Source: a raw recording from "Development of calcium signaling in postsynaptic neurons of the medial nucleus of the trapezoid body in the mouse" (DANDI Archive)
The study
The authors image calcium in neurons of the MNTB, an auditory brainstem relay in which each neuron is driven by a giant glutamatergic synapse, the calyx of Held. Slices come from mice aged one day to three weeks, spanning hearing onset at about day 12, and receive transmitter receptor agonists or trains of electrical stimuli.

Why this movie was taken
It is one of many recordings made to compare calcium signalling through different receptors across ages. Here AMPA, agonist of AMPA-type glutamate receptors, is applied to a slice from a male mouse at postnatal day 14. Application time and dose are not stored. Widefield GCaMP fluorescence brightens as calcium rises. Left: fluorescence at fixed contrast, uncorrected for bleaching. Right: dF/F against the first 40 s, roughly corrected for bleaching using the last 40 s, from -7.4% (black) to +22.2% (white); dark grey is no change. The correction can hide slow or lasting changes. Motion is uncorrected: paired light and dark edges suggest movement, slowly darkening cells may be bleaching, and bands or uniform shifts may be optical. The clip covers 0 to 594.9 s in 100 frames, about 6 s apart (every second raw frame, pixels binned 4x4). Scale and orientation are unknown.

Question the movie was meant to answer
Does calcium in MNTB neurons at this age change when AMPA is applied, and if so in which cells, when and for how long?

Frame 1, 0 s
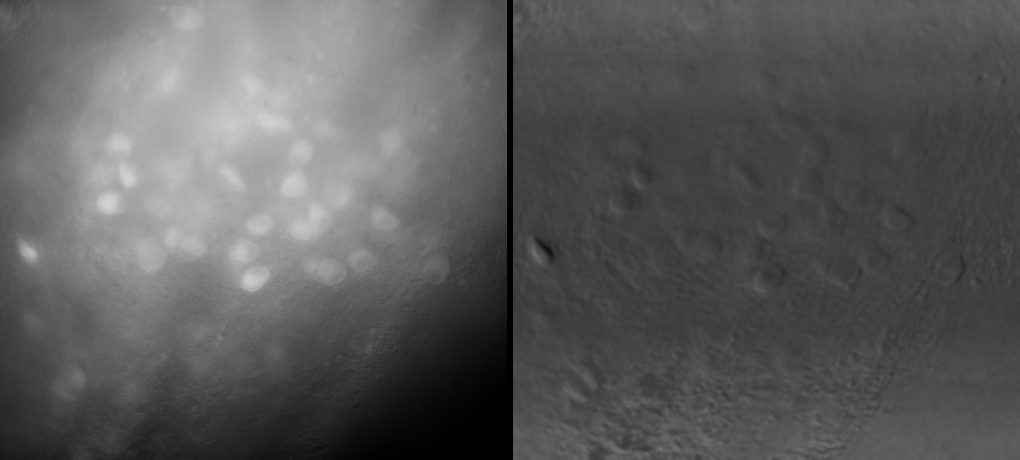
These are neurons of the MNTB in a brainstem slice, two days past the usual onset of hearing. Roughly two dozen round to oval cell bodies fluoresce with GCaMP, most probably principal neurons, over a haze from out-of-focus cells and neuropil. In the intact circuit, each principal neuron receives a calyx of Held, whose glutamate opens fast AMPA receptors and drives precisely timed spikes; the neuron then sends glycinergic inhibition to other auditory nuclei.

Applied AMPA bypasses calyceal release and activates the receptors directly. Calcium could then enter through calcium-permeable AMPA receptors and through voltage-gated channels opened by depolarization, while pumps, exchangers and internal stores work to remove it. Receptor desensitization and the strong low-voltage-activated potassium currents known in these neurons may limit the response. The movie therefore tests how much calcium rises, and in which cells.

For now the neurons appear to be at rest: no soma is brightened throughout in dF/F. The paired light and dark edges, strongest at an isolated bright cell beside the main group, indicate slight tissue movement rather than calcium entry. Some somata are brighter in raw fluorescence, but expression, focal depth and resting calcium cannot be separated here.

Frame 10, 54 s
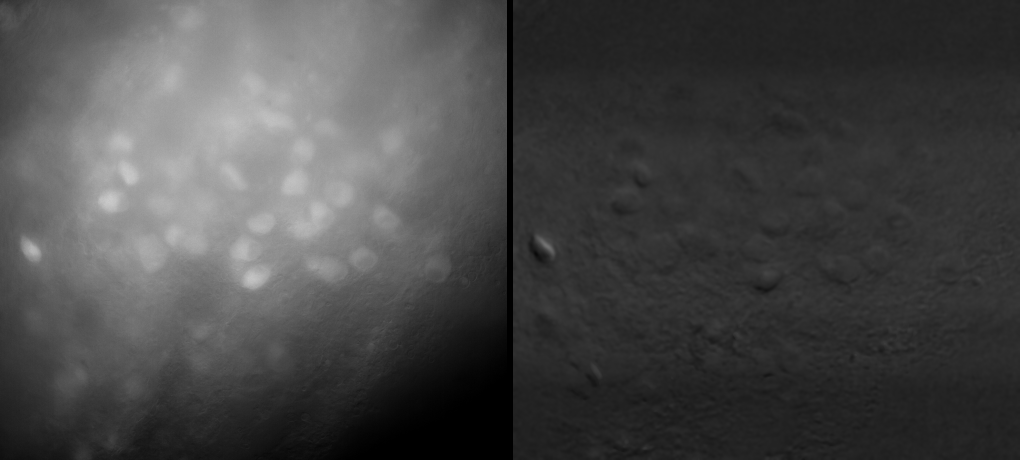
The MNTB neurons still show no convincing calcium response over these first 54 s. No soma brightens as a whole above its surroundings in dF/F, and the slight dimming spans neurons and neuropil alike, in bands that vary between frames. That pattern fits lamp or readout fluctuation plus bleaching better than calcium leaving many cells at once.

The slice itself is drifting slowly. The neurons shift together by a small fraction of a cell diameter, and the light-dark edges fade during the baseline, then return from about 36 s with roughly opposite polarity at the isolated bright cell. A few somata also look slightly sharper, so focus may be changing too.

Either AMPA has not yet reached these cells at an effective dose, or the receptors are active but somatic calcium rises too little to detect; without the application time, the frames cannot separate these. The absence of flashing somata also gives no sign of large spontaneous calcium transients, though brief or small ones could be missed at this sampling.

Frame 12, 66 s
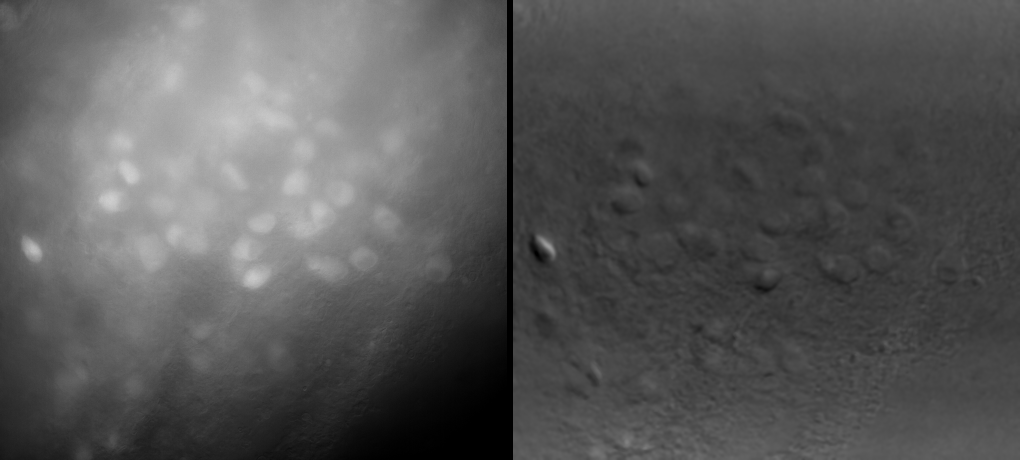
The MNTB neurons still give no clear calcium response. Fluorescence recovers toward baseline from 54 to 66 s, but the rise spans areas with and without somata and is strongest in bands at opposite margins of the slice, as illumination or readout fluctuation would produce. AMPA-driven entry should instead make individual somata stand out from the neuropil; here several in the main group stay level with it or look slightly darker.

The slice keeps drifting in the same direction: the light-dark edges strengthen on the isolated bright cell and on a bright neuron at the border of the main group. A few faint patches beyond that group look slightly lighter, but they are small, blurred and lie within the brightening band, so a focus shift explains them as well as calcium does.

The neurons therefore probably remain near resting calcium, either before effective AMPA exposure or with a somatic response too small to detect.

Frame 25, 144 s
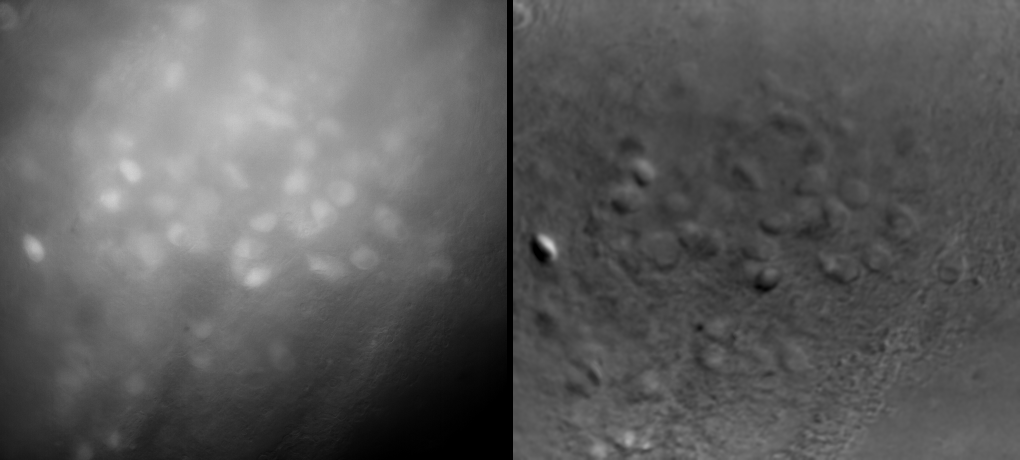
The MNTB neurons still show no identifiable calcium response: between 66 and 144 s no group of somata brightens abruptly or as whole cells. The changes build gradually and differ between neighbours. In the cluster nearest the isolated bright cell, one neuron becomes rounder and clearer while two beside it blur and darken. Dark specks in the tissue also sharpen, so the slice is probably moving through focus as well as sideways, where the light-dark edges keep growing.

The faint patches beyond the main group are now lighter and persist as the band there fades, so that band does not explain them. A slow calcium rise in those cells remains possible, but cells coming into focus would look the same. Light and dark rims around several somata could also reflect slight swelling, though defocus is simpler.

Dimmer somata are thus poor evidence for falling calcium, and a small AMPA-driven rise could be hidden by this movement.

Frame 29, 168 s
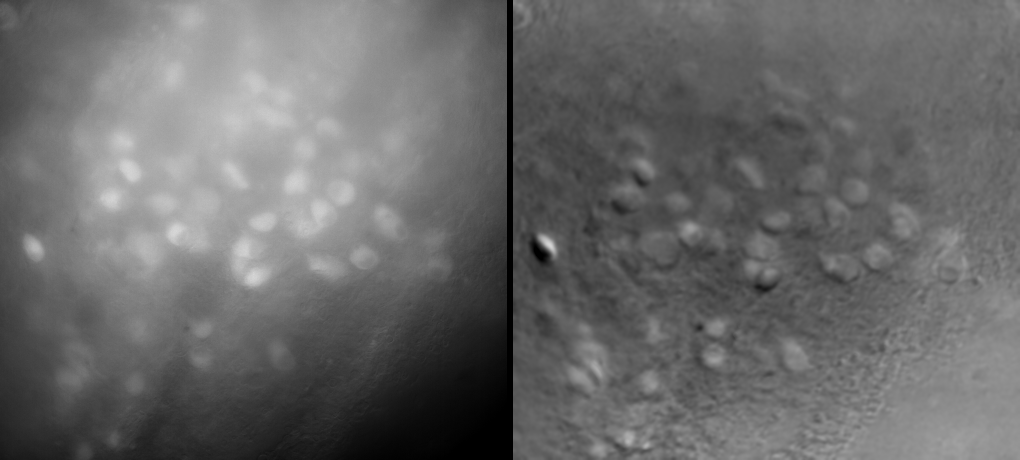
The MNTB neurons now show their first convincing calcium rise. Their somata held steady through 162 s, then by 168 s many brighten as whole cells by about 2-6%, in the main group and the scattered cells beyond it. Several that had looked dark, including an elongated neuron in the main group, are now lighter than their surroundings. Slow drift does not explain this: the cells keep their positions and outlines, and in the clearest ones the jump in contrast is several times larger than any earlier step.

The near-simultaneous onset fits AMPA reaching an effective dose. Calcium probably enters through voltage-gated channels opened by depolarization, of which mouse principal neurons past P12 carry L-, P/Q-, N- and R-types [PMC3289649], through calcium-permeable AMPA receptors, or both; the movie cannot separate them. The response is uneven. Cells at the edge of the group next to the cell-poor margin respond as clearly as any, while blurred cells at the opposite border change little and the isolated bright cell shows mainly its movement edges. Receptor density, health, depth or drug access could differ.

The cell-poor margin also lightens, starting slightly before the somata. Its fluorescence is so low that scattered light or an illumination change would show strongly, so it is weaker evidence than the somata.

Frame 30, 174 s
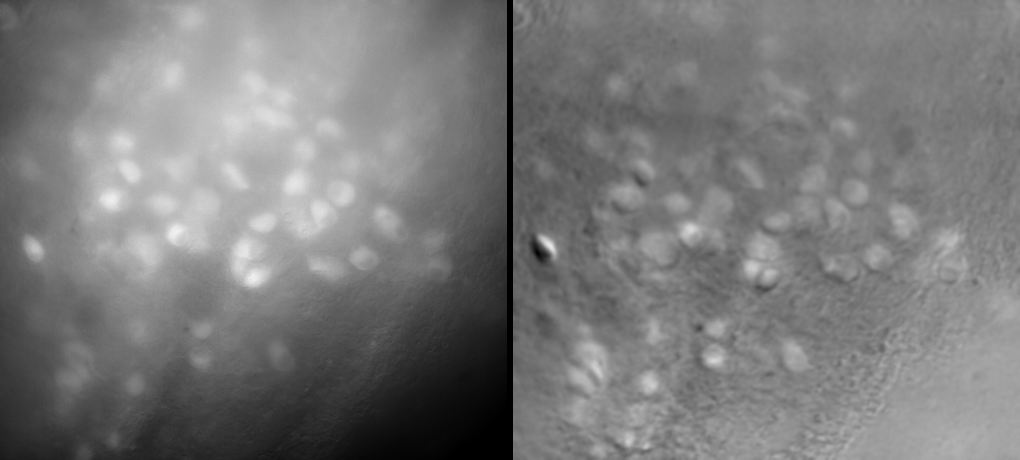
The calcium response is still growing steeply and recruiting more MNTB neurons 6 s after it first became visible. Responding somata gain roughly another 4-7% in this one step. Two touching somata at the border of the main group and a compact neuron near its centre brighten further, and a large, faint neighbour that was almost level with the tissue now stands out as a whole cell. In the cluster nearest the isolated bright cell, one soma lightens across most of its area and its dark rim shrinks, so calcium signal now outweighs the movement artefact there. Blurred cells at the border opposite the cell-poor margin, which had changed little, also begin to lighten.

The spread in timing probably reflects AMPA reaching cells at different depths, with differences in receptors, channels and buffering. The continued climb suggests that entry still exceeds clearance, although GCaMP kinetics add some delay.

The tissue between somata in the cell-rich region lightens by about 4%, the cell-poor margin by about 2%. This fits calcium in dendrites or out-of-focus cells, although scattered light and illumination contribute. The isolated cell is still unreadable because of movement.

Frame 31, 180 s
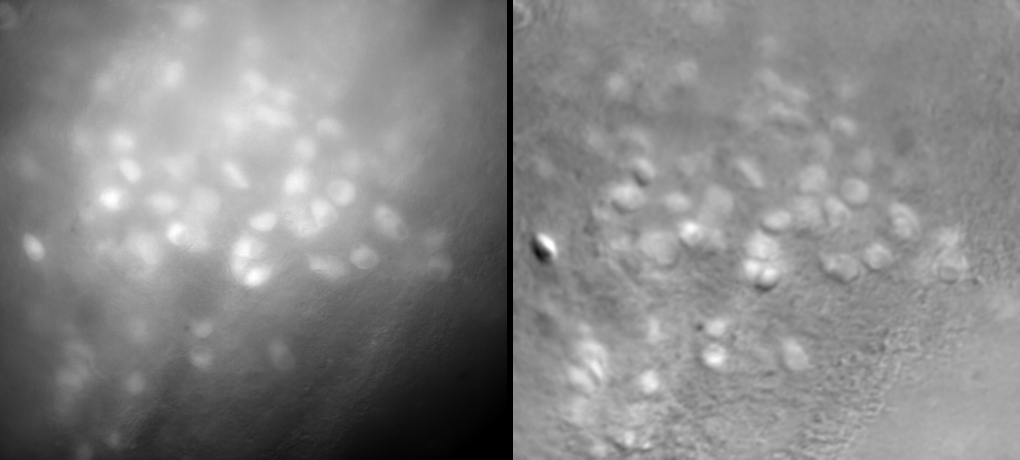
The MNTB neurons are still loading calcium, although the climb is beginning to slow. Most responding somata gain another 3-5% in these 6 s, against as much as 7% in the step before. No clearly new soma joins, but several stand out further from the tissue around them: the stacked neurons at the border of the main group, a bright neuron in the cluster nearest the isolated cell and a scattered neuron beyond the group. Entry therefore still exceeds removal in these cells. Cells beside the cell-poor margin gain less, so their rise is easing first.

The tissue between somata also lightens, by about 3%, while the cell-poor margin rises by less than 1%. A uniform lamp change would not favour the cell-rich region in this way. Calcium in dendrites, glia or out-of-focus neurons fits better, though scattered light from the bright somata must contribute.

The slowing may mean that pumps and exchangers are catching up with entry, or that desensitization or depolarization-driven potassium current is starting to limit it; none of these is visible here. No responding soma has begun to recover.

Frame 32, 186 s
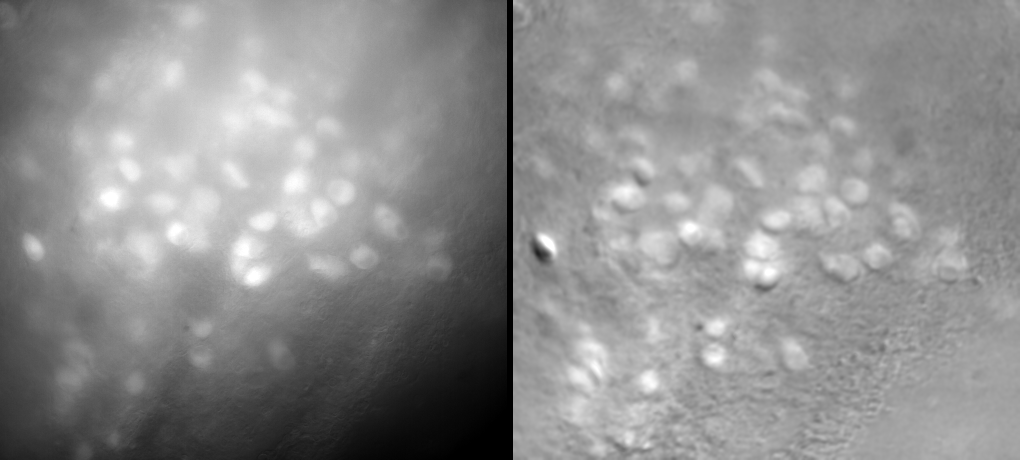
The MNTB neurons are approaching the peak of their calcium response, about 18 s after the rise first appeared. Most somata still gain about 1-3% in this step, well below the earlier pace, and now stand roughly 13-20% above their baseline fluorescence. The same somata remain light as whole cells and none is newly recruited. In the cluster nearest the isolated cell, the brightest neuron rises faster than the tissue beside it, so this is calcium rather than an illumination shift.

The cells do not level off together. Those beside the cell-poor margin have almost stopped rising, and one is losing a little contrast, while cells toward the isolated one continue to climb. AMPA may be reaching the two sides at slightly different times, or the cells may differ in receptors and clearance.

The slowing suggests that entry is coming into balance with pumps and exchangers, probably with AMPA still present. Incomplete receptor desensitization could sustain such entry, but slow clearance or GCaMP kinetics could also prolong the signal. The isolated cell still shows mainly movement edges, so its response remains unknown.

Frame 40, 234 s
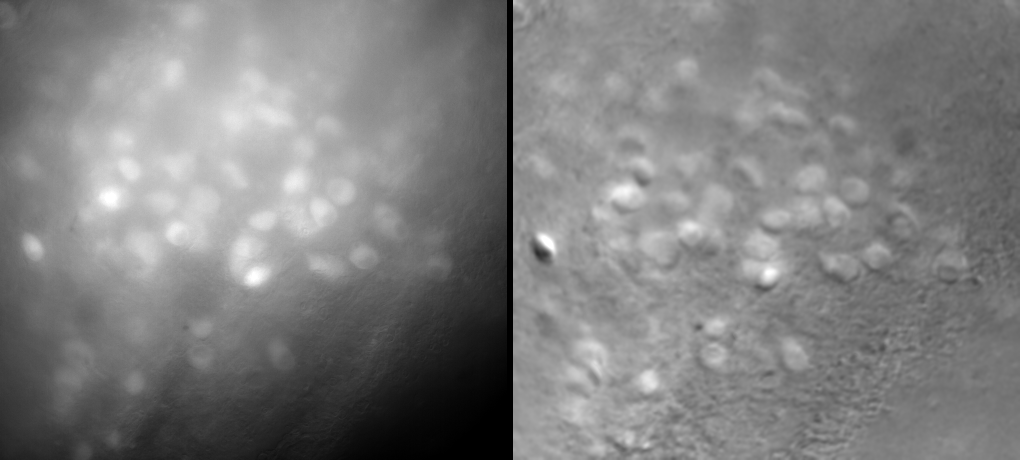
The MNTB neurons pass their calcium peak and begin to recover. Most somata are brightest near 192 s, about 24 s after the rise appeared and typically 14% above their level just before it, then fade from 198-204 s as removal outpaces entry. The cell-poor margin darkens too, so some of this is optical, but many cells also lose contrast with the tissue beside them: the upper neuron of the stacked pair, cells beside the cell-poor margin, and a scattered neuron whose centre fades to leave a light ring. Pumps and exchangers are probably clearing calcium as AMPA washes out or receptor desensitization cuts entry.

Recovery is uneven. Cells beside the cell-poor margin peak by about 186 s and fade first, whereas those toward the isolated cell hold until about 210 s. A drug front crossing the slice would give this order, but the diffuse tissue signal shares it, and the somata's contrast alone shows no clear order at onset. The lower stacked neuron and the brightest neuron of the cluster nearest the isolated cell stay near 20% to about 216 s, and their contrast grows as the tissue fades, suggesting prolonged calcium loading. Both reach the top of the display range, so their true peaks are unknown. A compact scattered cell also stays light.

The light rims left on fading cells could reflect residual drift, defocus or slight swelling; they are not secure evidence of calcium confined to the cell edge.

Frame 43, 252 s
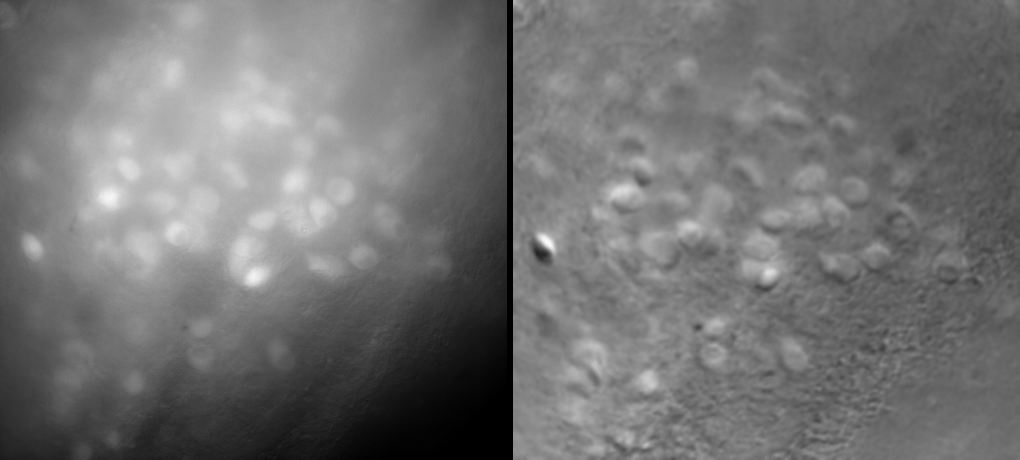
The MNTB neurons are still clearing calcium. Somata dim by about 2-4% between 234 and 252 s, a little more than the tissue around them, and most have now lost about half of their peak gain, roughly 80 s after the rise appeared. The clearest change is in the lower neuron of the stacked pair, which had stayed bright while others faded. Its core dims and loses contrast with the upper neuron, so its prolonged load now appears to be falling too. The bright neuron in the cluster nearest the isolated cell loses contrast in the same way. The compact scattered cell also dims, but the tissue around it dims almost as much. The sharp darkening at 240 s affects the slice margins far more than the middle of the group and largely reverses by 246 s, so it is optical.

Most somata remain modestly lighter than their surroundings. Residual AMPA may still drive some entry, or pumps, exchangers and mitochondria may be returning calcium slowly; GCaMP decay alone would probably be faster than this. Focus change since baseline could also leave such lasting contrast, as the unchanged light rims and strong edges on the isolated cell show, so incomplete recovery is not certain.

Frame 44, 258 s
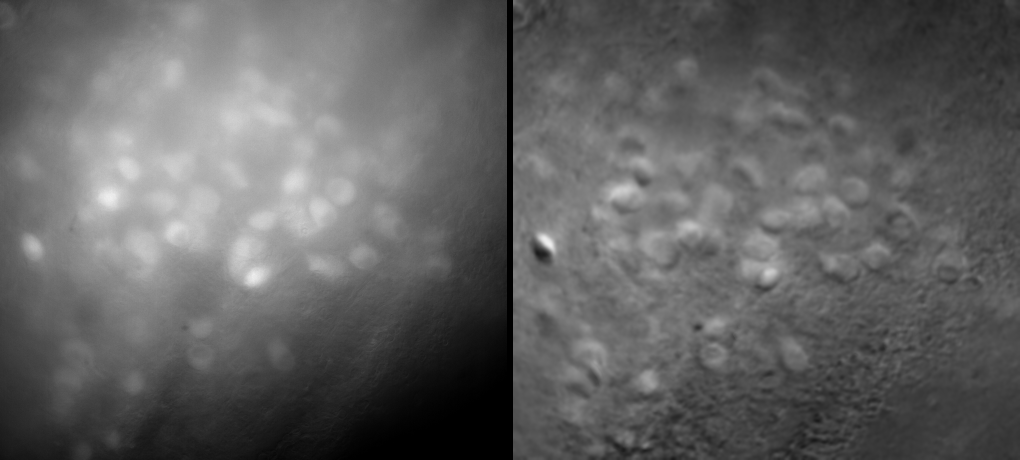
The MNTB neurons show no separate calcium change over these 6 s. The slice darkens in dF/F, most strongly toward two opposite margins, one of them cell-poor, while the middle of the main group barely changes. Somata in the darker zones, including the compact scattered cell, dim about as much as the tissue around them and keep their contrast with it. Calcium clearance should instead make somata fade into their surroundings, so this is most likely another illumination or readout band, like the one at 240 s.

The stacked pair and the compact central neuron also stay modestly lighter than their neighbourhood, about 90 s after the rise appeared. Any further calcium removal is therefore too slow to detect in one step. The remaining signal may reflect a small residual calcium load, with slow extrusion or lingering AMPA, but the unchanged rims and movement edges mean that lasting displacement or focus change could account for part of it.

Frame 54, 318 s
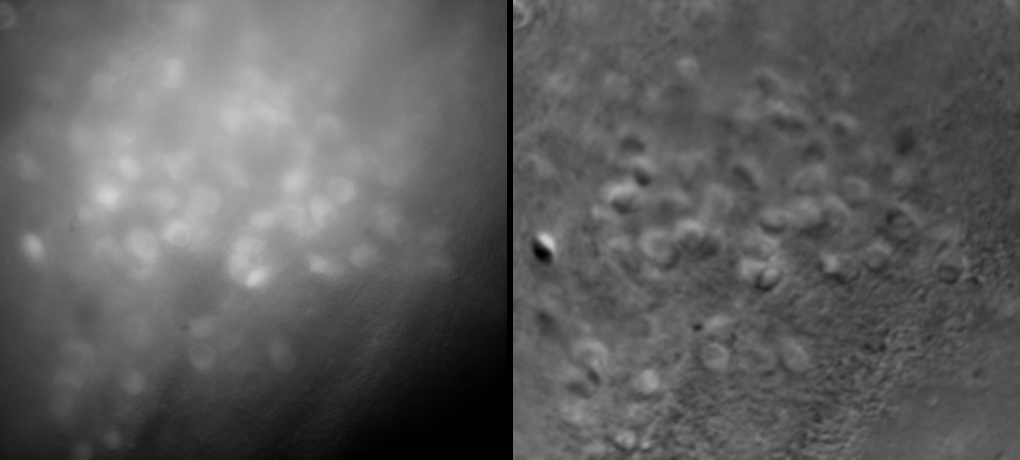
The MNTB neurons in the main group continue to clear calcium, and by 318 s many have lost most of the contrast they gained during the response. The lower stacked neuron changes most: its bright core stays distinct to about 276 s, then fades stepwise from 288 s until the lower part is dark, about 150 s after the rise appeared. The upper stacked neuron and the compact central neuron also dim relative to nearby tissue, so the flickering background cannot account for all of this. Pumps and exchangers are probably removing the residual load as AMPA-driven entry wanes.

Recovery remains uneven, since the compact scattered cell and its ring-like neighbour stay lighter than their surroundings. Darkened centres or edges in several main-group somata need not mean calcium below rest: cells brighter than the tissue may bleach faster than the correction allows, and the strengthening edges on the isolated cell show that movement or focus change continues.

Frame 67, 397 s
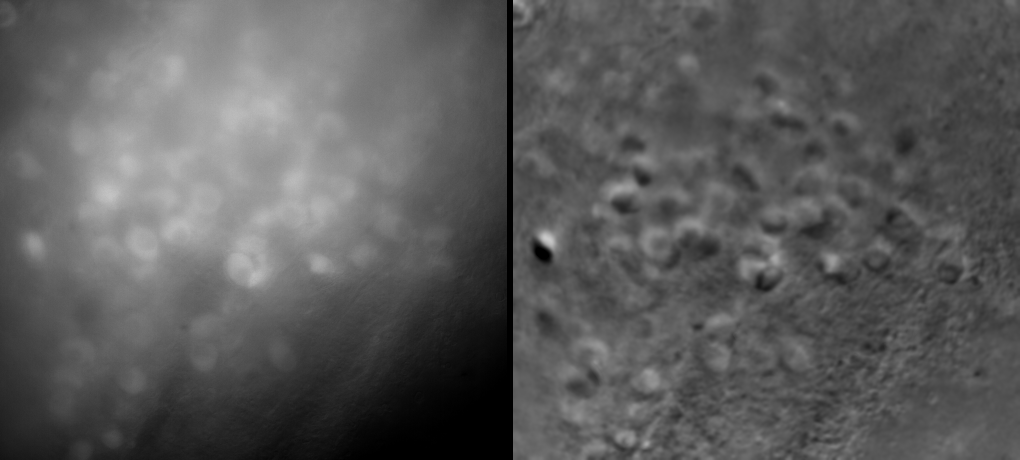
The MNTB neurons show no new calcium rise, and the AMPA response appears largely over in the main group, almost 4 min after it began. Several somata there darken slowly relative to nearby tissue, including cells in the cluster nearest the isolated bright cell and on the far side. The lower stacked neuron changes most: its bright raw-fluorescence spot fades gradually and it loses the last of its contrast. The broad darkening at 373-385 s, strongest at the margins at 385 s, reverses by 397 s and is optical.

The slice is also moving through focus. Beside the lower stacked neuron, another soma sharpens into a clear outline with a darker round area inside, probably a nucleus from which GCaMP is excluded, and a small patch next to it brightens in place. A border cell on the far side likewise becomes clearer. This gradual, local sharpening is unlikely to be calcium entry, and the same focus change could dim the lower stacked neuron, so its late fading is less secure as calcium clearance. Pumps and exchangers may still be removing a small load, but bleaching of bright cells and defocus explain the dark parts of somata at least as simply as calcium below rest.

The compact scattered cell and its ring-like neighbour stay light, the compact one fading only slightly. They could hold residual calcium or simply sit at a different focus than during baseline.

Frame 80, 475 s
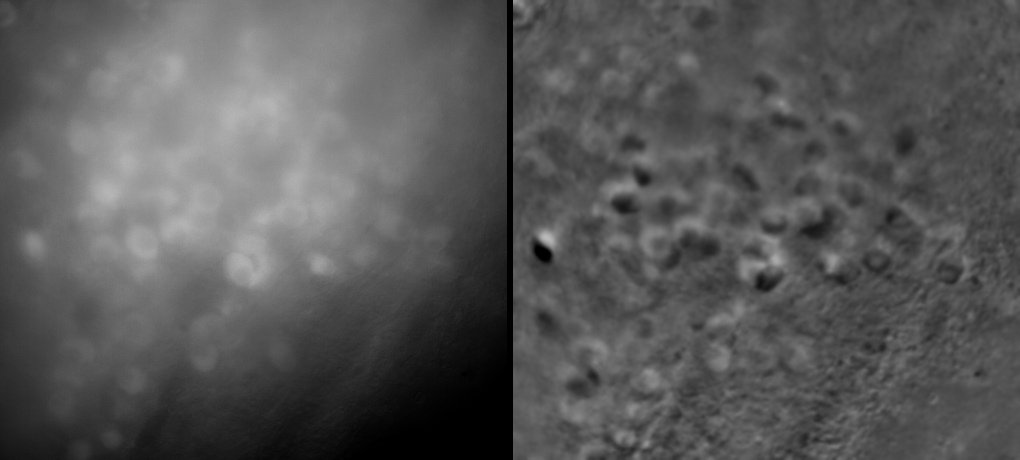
The MNTB neurons show no new calcium rise, while some scattered cells that had stayed light longest continue to fade slowly. The compact scattered cell and a large faint cell nearby lose a little contrast with the tissue by 475 s, about 5 min after the response began. The ring-like neighbour does not: it keeps or slightly gains contrast as its light area becomes more compact. Neighbours changing in opposite directions fit continued movement through focus better than a shared clearance of calcium.

Slow removal of residual calcium from the fading cells by pumps and exchangers remains possible, perhaps with mitochondria releasing stored calcium. Bleaching is at least as likely, because several main-group somata and the isolated cell also darken gradually, and the bright patch of the lower stacked neuron's raw signal evens out. The soma beside it keeps its clear outline and darker interior. The broad dimming at 433 s affects mainly the margins and reverses by 439 s, so it is optical.

